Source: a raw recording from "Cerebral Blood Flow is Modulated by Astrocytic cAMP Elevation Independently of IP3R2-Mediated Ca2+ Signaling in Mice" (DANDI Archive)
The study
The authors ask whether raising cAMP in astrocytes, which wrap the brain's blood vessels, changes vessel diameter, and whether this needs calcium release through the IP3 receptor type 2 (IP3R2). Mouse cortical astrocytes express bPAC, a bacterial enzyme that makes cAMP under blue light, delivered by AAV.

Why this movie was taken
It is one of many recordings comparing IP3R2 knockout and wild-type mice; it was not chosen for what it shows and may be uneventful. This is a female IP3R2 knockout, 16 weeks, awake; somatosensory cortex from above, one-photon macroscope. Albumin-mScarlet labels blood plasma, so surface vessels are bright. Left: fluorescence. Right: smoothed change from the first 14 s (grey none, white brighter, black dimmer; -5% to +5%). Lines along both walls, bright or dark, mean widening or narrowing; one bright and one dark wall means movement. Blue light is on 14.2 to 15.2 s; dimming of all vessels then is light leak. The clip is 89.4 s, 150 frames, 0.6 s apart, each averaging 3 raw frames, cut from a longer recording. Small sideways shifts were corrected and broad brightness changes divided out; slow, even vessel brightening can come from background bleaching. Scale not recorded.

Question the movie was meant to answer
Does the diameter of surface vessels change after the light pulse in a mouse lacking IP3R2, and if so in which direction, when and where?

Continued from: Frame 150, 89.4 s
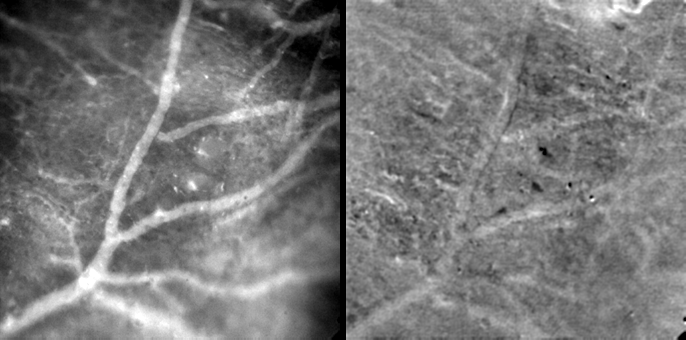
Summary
The surface vessels carry blood across the somatosensory cortex. Smooth muscle actively sets arterial diameter, whereas veins largely follow pressure and volume. Astrocytes, unseen here, could influence arterial tone once bPAC makes cAMP.

The trunk, lower branch and fine side vessels moved as one system, probably a pial artery with its arterioles. Their lumens widened by about 11% at 6.6 s, before light, were nearly back by 7.8 s and about 5% narrow at 10 to 11 s. They widened by 14 to 17% at 15.6 to 16.8 s, just after the pulse, lost most of this by 18.0 s and were 4 to 6% narrow at 19.8 to 21.0 s. Without new light, dilation recurred at 46.2 s (14%), 60.6 s (6%), 78.0 s (12%) and 83.4 s (8%), with swings of a few per cent between. By 89.4 s the tree was at its pre-light diameter.

Fast, large swings over several seconds fit vasomotion, which in awake mice is strongest in arterial walls and weakest in veins (PMC12361817). Several dilations came with brain displacement, so movement or arousal probably drove them. The upper branch, probably a vein, hardly joined these swings; it widened by about 3% at 18 to 20 s and then slowly recovered.

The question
Partly. The probable arterial tree dilated after the pulse, peaking 2 to 3 s after light onset, and then briefly constricted. This was the largest dilation of the clip, and a second recording of the same mouse shows a similar one, about 16% at 16.2 s, so it is probably linked to the pulse. Its cause is not settled. Dilations of 11 to 14% occur without light, so a startle is plausible; blue light alone can relax arterioles (PMC5290324); and cAMP can rise within about a second (PMC8522238). If cAMP was the cause, IP3R2 was not needed. No sustained dilation or constriction is visible through 89.4 s.

The main limits are displacement, a reference containing a spontaneous dilation, vessel classes inferred without a wall marker, unmeasured bPAC activity, and no light-only control. One knockout mouse cannot show how the response compares with wild type.

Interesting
1. The trunk and its side vessels dilate within about a second or two, then often narrow below baseline (6.6 to 11.4 s, 16.2 to 21.0 s, 83.4 to 85.8 s). Smooth muscle may relax with arousal and then regain excess tone. I am moderately confident; motion in depth could mimic part. Tracking locomotion and pupil size with smooth-muscle calcium would test it.

2. The upper branch and another wide, steady vessel widen by only 2 to 3%, peaking when or after the tree has already narrowed, and recover over 20 s or more. Veins distended by the extra arterial inflow would do this. Confidence is moderate, because the same mouse's second recording shows a similar small, later widening, but focus could contribute. Measured flow direction and a smooth-muscle label would identify these vessels.

3. A short segment crossing the upper trunk was bright from about 46 s and was gone by 63.0 s, after briefer flashes near 15 to 16 s and 28 s. Slow, plasma-rich flow replaced by red cells could explain it. Confidence is low; focus or local displacement remains possible. Fast line scans with labelled red cells would decide.

